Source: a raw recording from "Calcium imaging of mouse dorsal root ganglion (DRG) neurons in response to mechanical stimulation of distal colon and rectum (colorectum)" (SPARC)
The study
The authors keep mouse colorectum, spinal nerves and DRGs connected ex vivo in warm Krebs solution, stimulate the colorectum mechanically, then chemically, and record which DRG neurons respond and where they lie. The collection was made to characterise colorectal afferents across thoracolumbar and lumbosacral ganglia.

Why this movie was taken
It is one of many routine recordings, not chosen for what it shows, and may be uneventful. It films the L2 DRG of mouse 20200702 (female, 29.9 weeks, saline group). VGLUT2 sensory neurons express GCaMP6f (brighter when calcium rises); widefield. From the file name, the stimulus is probably graded colorectal distension (15 to 60 mmHg steps); onset times are not recorded. Only a small share of a ganglion's neurons serve the colon. Top: fluorescence as deposited, reduced. Bottom: same field, aligned, showing each spot's rise over baseline relative to its surroundings (black none, white 4%), lightly smoothed; it hides field-wide changes, and movement, focus shifts or debris can light it up. 175 frames, one in 12 of 2100, so brief events can be missed. No time stamps (complete recordings last about 30 to 35 s); scale unknown.

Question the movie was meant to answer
Do any neurons in this ganglion change their calcium signal during the recording, and if so, where and when?

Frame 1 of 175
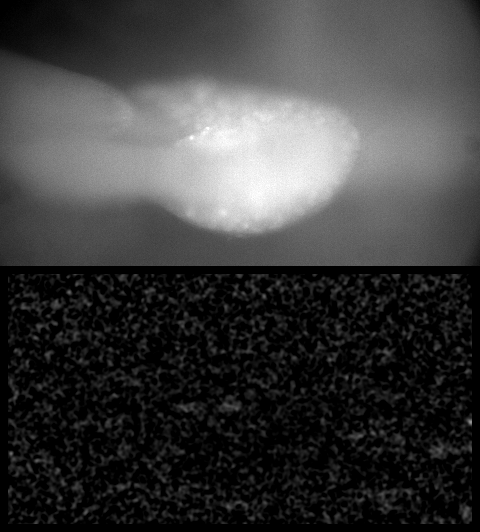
The L2 ganglion holds the cell bodies of sensory neurons, each sending one axon branch to the periphery and another into the spinal cord. A small share of them reach the colorectum. Stretch of the gut wall normally opens mechanically gated channels in their endings, and the resulting spikes travel along the nerve. As a spike invades the soma, voltage-gated calcium channels let calcium in, and GCaMP6f brightens within a fraction of a second, then fades more slowly as calcium is pumped out. Distension, probably graded, will test which somata here receive that drive.

For now the ganglion appears to be at rest. Its swollen, cell-packed body glows well above the smoother, dimmer nerve trunk joining it, with rounded somata resolved mainly along its margins; deeper cells blur together in widefield. A few points near the inner edge by the nerve are already bright, perhaps from high resting calcium, strong GCaMP6f expression, damaged cells or autofluorescence; brightness alone does not show firing. The rise map has no distinct soma-sized signal within the ganglion. Two faint flattened patches lie beside and deeper than those points, but they sit on the rims of round shadows that recur at the same place in other recordings of this ganglion. They are probably dust on the optics, uncovered by a slight offset of the tissue, not neurons. The remaining patches lie outside the ganglion.

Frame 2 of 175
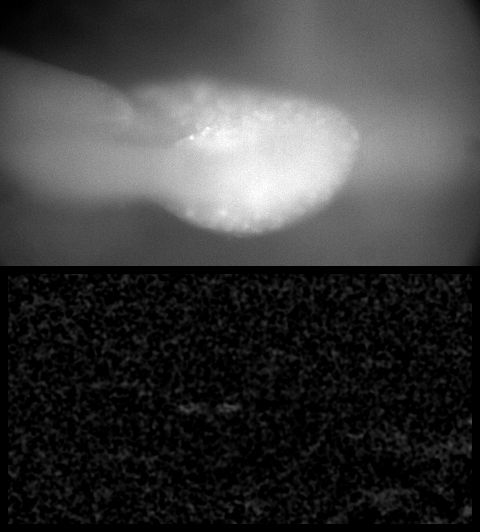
The ganglion still appears to be at rest, with no soma showing a new calcium rise. If the recording has the usual length, the two frames are roughly 0.2 s apart. That is long enough for a spike burst to begin lifting GCaMP6f fluorescence in a soma, so a strongly driven neuron could already have started to brighten.

The only features that persist within the ganglion are the two faint, flattened patches near its inner edge. They stay on the rims of what are probably dust shadows and do not strengthen, so they carry no information about firing. Neither the tissue's position nor its sharpness changes measurably between the frames, and the bright points nearby are unaltered. Colonic afferents here may not yet have been stretched, may lie below threshold, or may be hidden at depth; one interval of silence cannot distinguish among them.

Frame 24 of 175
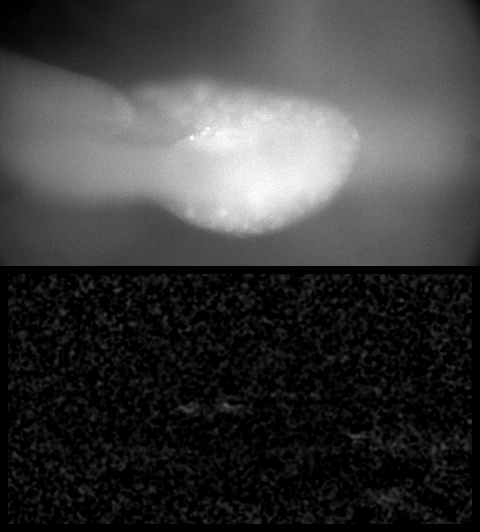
The ganglion's neurons remain quiet over roughly the next four seconds, with no soma showing a rounded calcium rise that builds and then decays. Sustained firing should have been visible by now: GCaMP6f follows each burst quickly, and stretch-sensitive colonic afferents that adapt slowly would keep adding calcium while the gut stayed distended. Either distension has not begun or is still below threshold, or the few colonic neurons here are absent, too deep or too weakly driven to resolve.

The two flattened patches near the inner edge hold steady, and a faint streak at the far margin curves like the lower rim of a small disc. All three are rims of shadows fixed to the optics, probably dust, so their steadiness says that the tissue is holding its position. Somata along the margins keep the same sharpness throughout, which argues against a focus drift that could hide or mimic a calcium change.

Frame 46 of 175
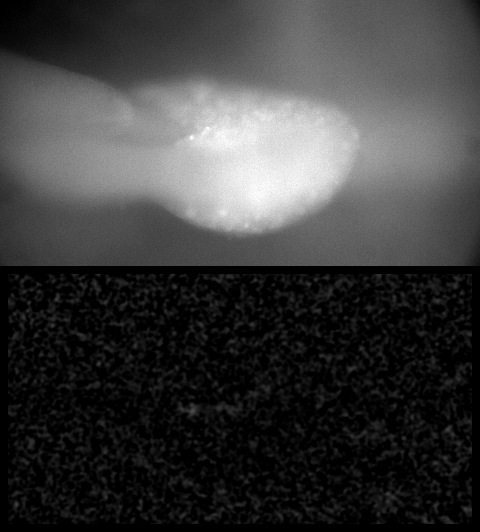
The ganglion's neurons stay quiet for roughly four more seconds, with no soma brightening as a rounded spot and then decaying. About nine seconds of recording, at the usual length, have now passed without a resolvable response. Slowly adapting colonic afferents under an effective stretch would normally fire throughout it and hold somatic calcium up, so sustained strong drive to the visible neurons is unlikely so far. Brief firing between sampled frames, or in deep cells, could still be missed.

The far-margin streak fades gradually, and one of the two inner-edge patches dims while the other does not. These are rims of dust shadows, so the change reflects a very slight slide of the ganglion, a small fraction of a soma's width, and not calcium leaving neurons. A weak distension could tug the ganglion that little through its nerves, but so small a slide cannot show it.

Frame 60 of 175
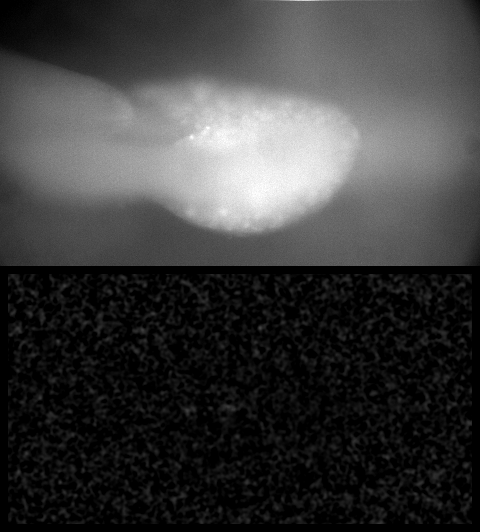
The ganglion's neurons still show no resolvable calcium response over roughly three more seconds, about twelve into a recording of usual length. No soma gains a rounded signal that rises and then decays, so there is still no sign of sustained colonic drive to the visible cells.

The main event is mechanical. The two dust-rim patches near the inner edge brighten until about frame 55, then drop together from frame 57 as the ganglion begins to slide slightly under the optics. The start of this slide falls at about the same frame in two other recordings of the same ganglion, so it probably belongs to the stimulus protocol and not to chance drift. A distension step pulling on the attached nerves could do this. Somata along the lower margin are no sharper than before, which fits a sideways slide better than a focus change.

The bright sliver at the field's edge is not tissue or debris. It is the filled border left where the deposited recording was shifted to keep the ganglion in place.

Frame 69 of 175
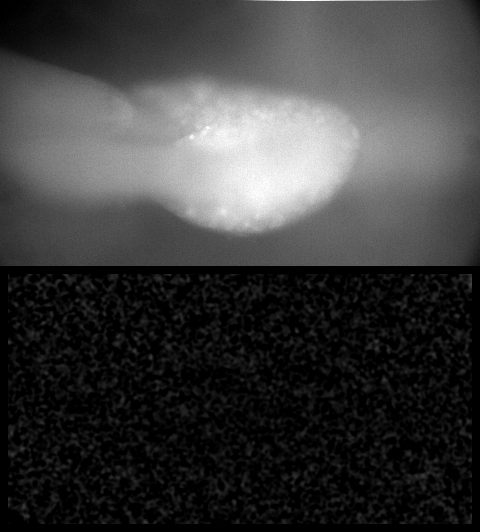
The ganglion's neurons remain quiet over roughly two more seconds, about 13 to 14 into a recording of usual length. No soma, along the margins or in the body, holds a rounded calcium rise, so there is still no sign of sustained drive from the gut.

The ganglion stays slightly displaced through this interval, and the dust-rim patches near the inner edge sink into the flicker because the tissue has moved to about its average position over the recording. Their loss is therefore not calcium clearance. If a distension step is holding the nerves under tension, the afferents visible here are not answering it strongly.

Few responders would not be surprising: tracing in mice places most distal-colon afferents in L6, with far fewer in S1 and T13 to L1, and found no proximal-colon neurons from L2 downward (PMC11263295). L2 may thus contain very few, and deep ones would be blurred.

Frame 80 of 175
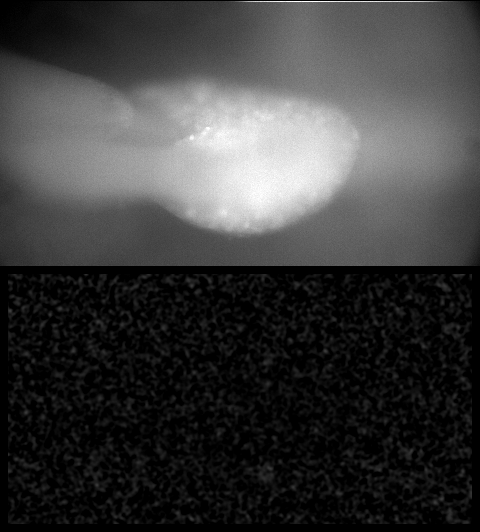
A spot deep in the lower part of the ganglion begins to brighten, the first plausible neuronal signal in the recording. It rises out of the flicker from about frame 73, holds at a low level for more than a second, then climbs further at the end of the interval. This gradual build-up is not one-frame noise. A soma firing a few spikes at a time could produce it, each spike adding calcium before the last has been cleared. The glow is soft and broader than the sharply resolved somata at the margins, as expected for a cell below the plane of focus whose light is spread and diluted by its neighbours. The rise is only about half a percent of local brightness, so it remains tentative.

The other visible neurons stay quiet. The ganglion itself holds nearly still, slightly displaced, so movement does not obviously explain a rise confined to one place. No dust shadow lies at the site.

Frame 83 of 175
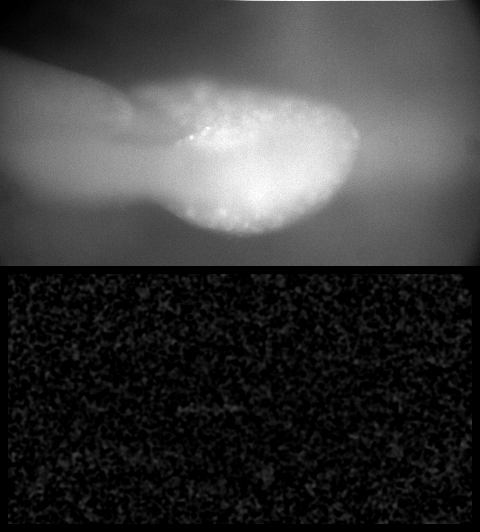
The deep neuron in the lower ganglion probably reaches the top of a small calcium transient. Its soft spot peaks about one sampled frame after the last note and has only begun to weaken by the end of the interval, at roughly 0.5 to 0.8 percent above its surroundings. Low-rate firing could produce this, with calcium entering a little faster than it is cleared. The slow climb does not look like the brisk onset of a strong burst. Nothing in its shape shows whether the drive came from the colon or arose spontaneously.

Movement is a rival, because the ganglion slides back at frame 81 to about where it lay before. A thin streak then appears near the inner edge, where dust rims meet a fixed line across the middle of the field. However, the spot was already rising before that slide and did not glow when the tissue lay in a similar position earlier. The other visible neurons remain quiet.

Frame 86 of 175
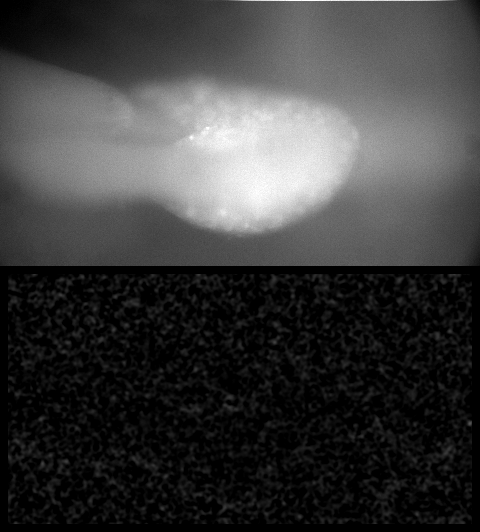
The deep neuron in the lower ganglion probably loses its calcium over this half second. Its soft spot fades steadily from frame to frame and is close to the background flicker by the end. A gradual fall is what clearance looks like: firing stops or slows, and pumps and exchangers remove calcium over several sampled frames. Noise would have vanished at once. The slow rise followed by a smooth fall lasts more than two seconds in all, which strengthens the case for a real, weak transient, though its small size and soft outline still leave a focus effect possible.

The tissue holds its position meanwhile, so a slide does not explain the fading. The thin streak near the inner edge breaks up into two short arcs that lie on dust-shadow rims. The rest of the ganglion shows no response.

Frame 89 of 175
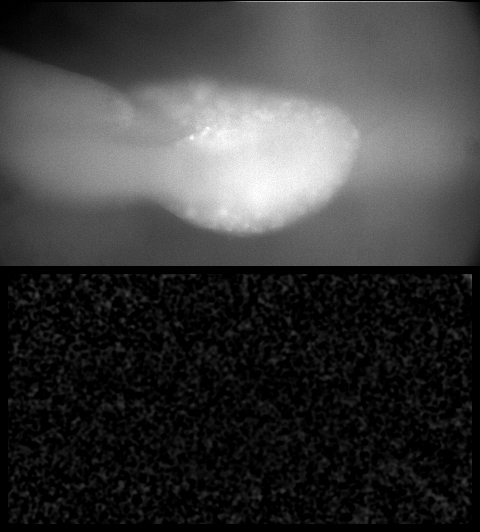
The deep lower-ganglion neuron is back at baseline, its spot lost in the flicker by about frame 88, and no other soma gains a calcium rise. If it fired, that episode is over.

The ganglion starts to slide again at the end of the interval, between frames 88 and 89. The dust rims near the inner edge lose their deeper halves, and faint arcs begin to show on the opposite side of each disc, with a similar one at the far margin. Three separate neurons would not switch in step like this; one moving tissue under fixed shadows does. Brightening at a corner of the field is the edge of the illuminated area shifting with it. The slide begins at the same frame, within one or two, in two other recordings of this ganglion, so it is probably part of the stimulus protocol. It is also larger than the previous one, as a stronger distension step pulling on the nerves would be.

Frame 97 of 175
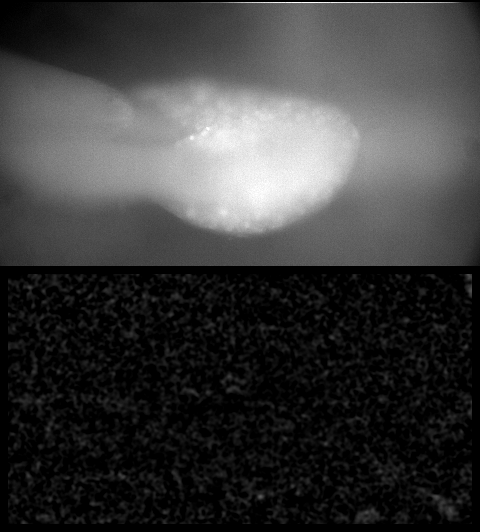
The ganglion's neurons show no calcium response over roughly another 1.5 s, although the preparation is probably being pulled. The site of the earlier deep spot in the lower ganglion stays dark throughout.

The ganglion remains displaced by more than in the previous slide. The arcs near its inner edge now lie on the nearer, nerve-side rims of the same dust shadows, opposite to where they lay at the start, which is what reversing the offset would do. A small bright point at the lower margin strengthens at the same time; it borders a sharply resolved soma and follows the displacement, so it is an edge effect and not calcium entering the cell. The diffuse patches outside the ganglion lie where there are no DRG somata.

If this is a held distension step, slowly adapting afferents should be firing through it. None of the visible somata shows that, so any colonic neurons here are few, deep or weakly driven.

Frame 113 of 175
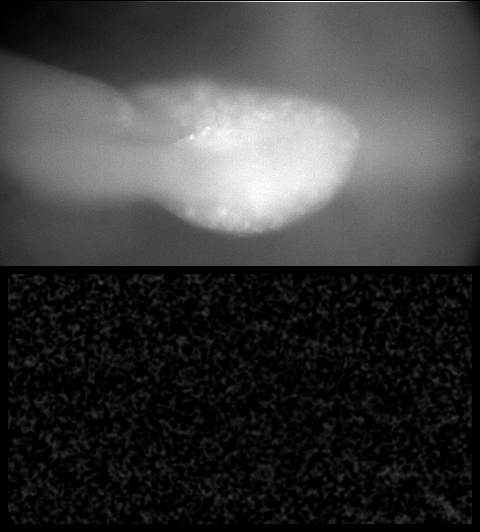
The deep neuron in the lower ganglion probably has a second calcium rise. The same soft spot that lit earlier comes up again from about frame 99, is clearest around frames 103 to 105, and weakens slowly afterwards without quite reaching the flicker by the end. Return to one site after a dark gap favours a cell over noise. Low-rate firing would again suit its slow climb and small size, about half a percent.

The ganglion is displaced for most of this interval, so movement must be considered. Yet the spot was dark during the first part of the same displacement, while the dust-rim arcs near the inner edge were already lit. Position alone does not explain it, though a slow focus change might. If the displacement marks a distension step, the neuron began firing almost two seconds into it, which argues against a simple stretch response but does not exclude delayed recruitment.

Toward the end the ganglion slides back, and the arcs, the lower-margin point and the outside patches weaken together.

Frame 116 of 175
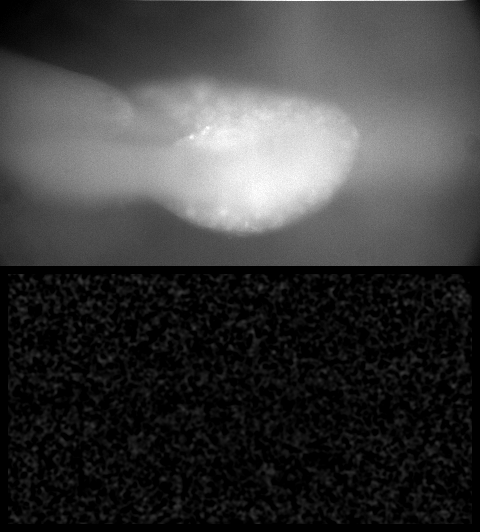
The deep lower-ganglion neuron has not fully returned to rest. Its soft spot lingers at a low level and begins to strengthen again at the end of the interval, at the same site as the two earlier rises. A cell firing irregularly, so that calcium never quite clears between small groups of spikes, could behave this way. The change is barely above the flicker and needs the next frames to count.

The ganglion has meanwhile slid back close to its undisplaced position. The arcs near the inner edge and at the far margin are lost with it, and so are the patches outside the ganglion. That shared loss is mechanical and says nothing about calcium being cleared. If a distension step has just ended, no other soma shows a glow that outlasts it, so strong firing in visible cells during the step is unlikely.

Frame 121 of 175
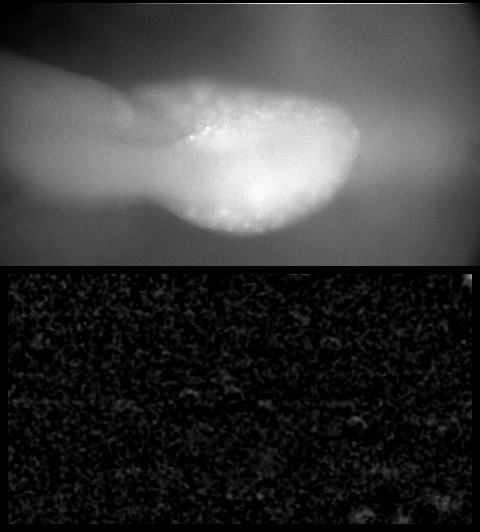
The deep neuron in the lower ganglion probably has a third small calcium rise. The spot brightens again at the same site over frames 116 to 119 and starts to fade before the interval ends, while the ganglion lies almost undisplaced. The arcs on the dust rims are weak at that time, so this rise is not part of a movement event. It also falls in the pause between displacements, so if those mark distension steps the cell is not simply following stretch. Ongoing spontaneous firing is the easier reading.

At frame 121 the whole ganglion shifts abruptly, by more than before. Arcs appear at once on the inner-edge and far-margin shadows, with patches outside the ganglion. Neurons cannot account for signals where there are no somata. The jump occurs at the same frame, within one or two, in two other recordings of this ganglion, and follows the previous slide by about the interval that separates response onsets in L1 and L6 distension recordings. It is therefore probably the pull of the strongest distension step.

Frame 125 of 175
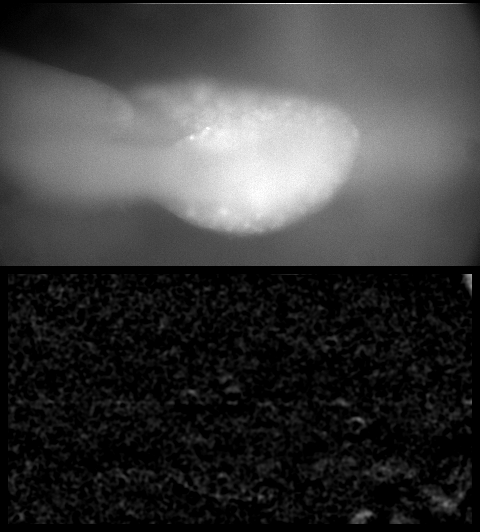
The ganglion's neurons show no clear calcium response during the first 0.8 s after the jump, although the preparation is probably under its strongest pull. If this is the highest distension pressure, even high-threshold colonic afferents should be recruited; in lumbosacral ganglia studied in the same way, some respond only to noxious pressures (PMC6513768). No resolved soma here brightens.

The arcs near the inner edge and at the far margin strengthen as the tissue settles into its new position. They are rims of fixed shadows, probably dust, so the partial ring at the far margin is not cytoplasm around a nucleus. The row of small points along the lower margin follows the edges of sharply resolved somata, where a slide of a fraction of a cell width leaves a bright fringe. Those somata are at least as sharp as before, so focus has not been lost.

The deep lower-ganglion spot fades as the displacement begins. Its calcium may be clearing, but the slide makes that uncertain.

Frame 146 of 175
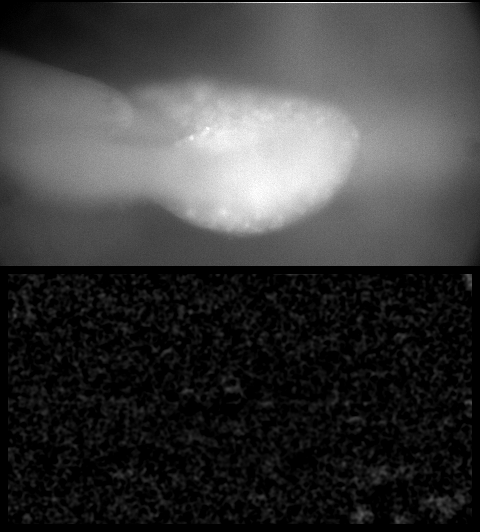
The ganglion's neurons show no convincing calcium response over roughly four more seconds, about 25 to 29 into a recording of usual length, although the tissue is held displaced almost throughout. The plateau lasts about 25 sampled frames, or four to five seconds. That is close to the five-second distension steps used in this kind of preparation (PMC6513768), and it ends at the same frame, within one or two, in two other recordings of this ganglion. The ganglion is therefore probably being pulled through its nerves while the colon is stretched.

During a step of that length slowly adapting afferents would hold their somata bright. What holds here instead are arcs on fixed dust shadows, fringes along the lower margin and patches outside the ganglion, all mechanical. The deep lower-ganglion spot stays weak, so the cell that was probably firing before the step is not driven by it.

From frame 145 the tissue slides most of the way back, and all of these signals weaken together.

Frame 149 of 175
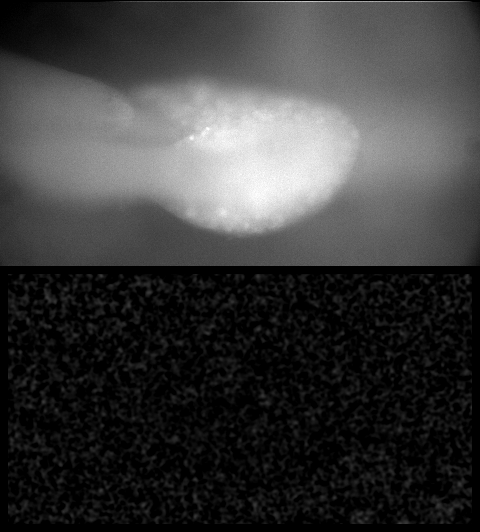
The ganglion's neurons are quiet over roughly 0.6 s, about 29 s into a recording of usual length, while the tissue slides further back toward its resting position. The last arcs on the dust rims and the patches outside the ganglion dim together, and the bright inner-edge points stay bright.

This is a useful test of the long plateau, which was probably the strongest distension step. A neuron firing strongly through it would probably have left a rounded, fading glow in its soma, because calcium is pumped out more slowly than it enters. No such afterglow appears in the resolved somata or at the deep lower-ganglion site. Weak firing, or a response in a deep cell, could still have been missed. So these visible neurons probably do not carry strong input from the colon, though without a pressure record the timing of the step stays an inference.

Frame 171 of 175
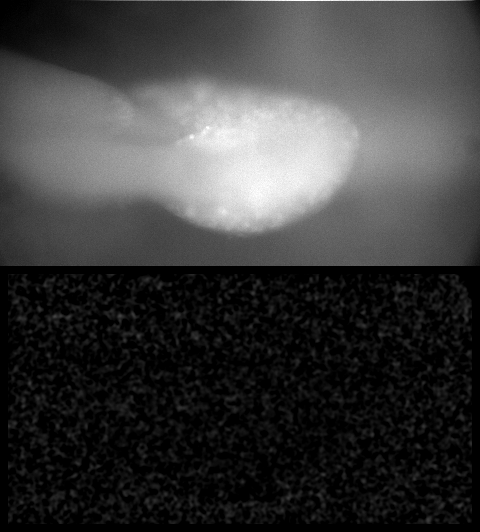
One small spot, about the size of a soma, brightens twice in the upper half of the ganglion during roughly four seconds after the tissue has moved back. It lies just below the band of resolved somata, is clearest around frames 154 to 158, fades, and returns around frames 163 to 166 before sinking. Two short rises at one place could be a neuron firing in two groups of spikes after the probable distension step, each followed by calcium clearance. It was not lit when the ganglion lay in similar positions earlier, so position alone does not explain it. However, it is faint, about half a percent, close to the strongest flicker elsewhere in the ganglion, and a dust shadow lies right beside it. It is a weak candidate.

The deep lower-ganglion spot does not light again clearly. The other visible somata stay quiet, and the bright inner-edge points persist without a rise. Apart from that one site there is no delayed firing after the pull on the nerves.

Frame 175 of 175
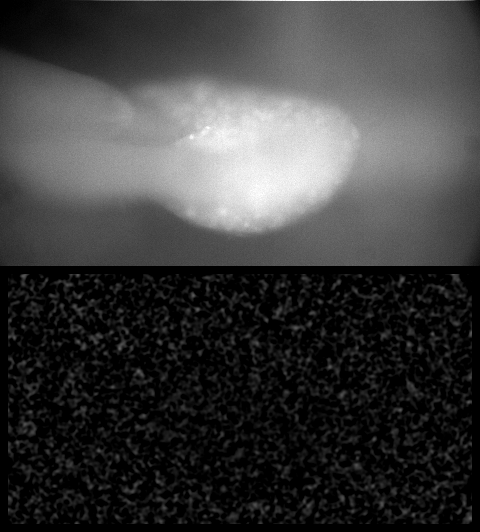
The ganglion's neurons end the recording at rest, with no soma gaining a calcium rise over roughly the last 0.8 s. The grain of the rise map strengthens in the final frame alone, but it does so across the nerve trunk and the surroundings as well as the ganglion, and most clearly where tissue is dim. Neuronal firing would light separate somata, so this is noise, probably because less averaging is possible at the recording's end.

For the question asked, one deep soma in the lower ganglion probably changed its calcium, weakly and three times, and a second site in the upper half is only possible. Neither followed the displacements that probably mark distension. The arcs at the ganglion's edges are dust shadows uncovered by that movement. Strong, sustained drive from the colon to the visible somata is therefore unlikely, but brief, weak or deep responses could be missed, so this does not show that L2 lacks colonic afferents.

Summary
DRG neurons carry spikes from the periphery, including a few from the colorectum, toward the spinal cord. Gut stretch opens mechanically gated channels in the colonic endings. Spikes invading the soma let calcium in through voltage-gated channels, and GCaMP6f reports it as a quick rise and slower fall. Those mechanisms are known from other work; this movie shows an almost silent ganglion.

Assuming the usual 30 to 35 s length, no soma responded during the first 12 s or so (frames 1 to 72). A soft spot in the lower ganglion, probably one deep neuron, then rose and fell three times at the same site (about frames 73 to 87, 99 to 112 and 116 to 121), each time by only about half a percent. The ganglion was displaced in steps of growing size, at about frames 57 to 80, 88 to 113 and 121 to 145. Arcs and outside patches lit with these steps; the arcs are rims of dust shadows on the optics. A fainter soma-sized spot in the upper half brightened twice near the end (about frames 153 to 167). The recording ended at rest.

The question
One neuron probably changed its calcium, weakly: the deep lower-ganglion site, clearest at frames 80 to 83, 103 to 105 and 117 to 119. It went dark and lit again while the tissue kept the same displacement, so position alone does not explain it. The same site also lit, at a different time, in another recording of this ganglion. The upper site, clearest at frames 154 to 158 and 163 to 166, is only possible; it barely exceeds the flicker and lies beside a dust shadow. Neither follows the displacement steps, and no resolved soma shows strong, sustained firing. In L1 and L6 recordings prepared the same way, responding somata are far brighter and switch on at intervals of about 33 sampled frames. Brief, weak, deep or unsampled responses could be missed, so the silence cannot show that L2 is insensitive to distension.

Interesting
1. The displacement steps probably mark the distension. They grow in size, start about 32 sampled frames apart and recur at the same frames in two other recordings of this ganglion; the last lasts four to five seconds, near the five-second steps used in this preparation (PMC6513768). The gut may tug the ganglion through its nerves. Logging pressure and repeating with the nerve slackened would test it.

2. The deep neuron seems active on its own schedule, not with the steps. It could be spontaneously active, or serve another organ. Its size makes a focus effect hard to exclude. Focusing on that cell, and recording without distension and with spikes blocked, would decide.

3. A few inner-edge points stay bright throughout without a reliable rise. They could be strongly expressing cells, damaged cells with high calcium, or autofluorescent material. Their persistence is clear; their identity is not. A viability dye and a second emission band, then brief nerve stimulation, would separate these.

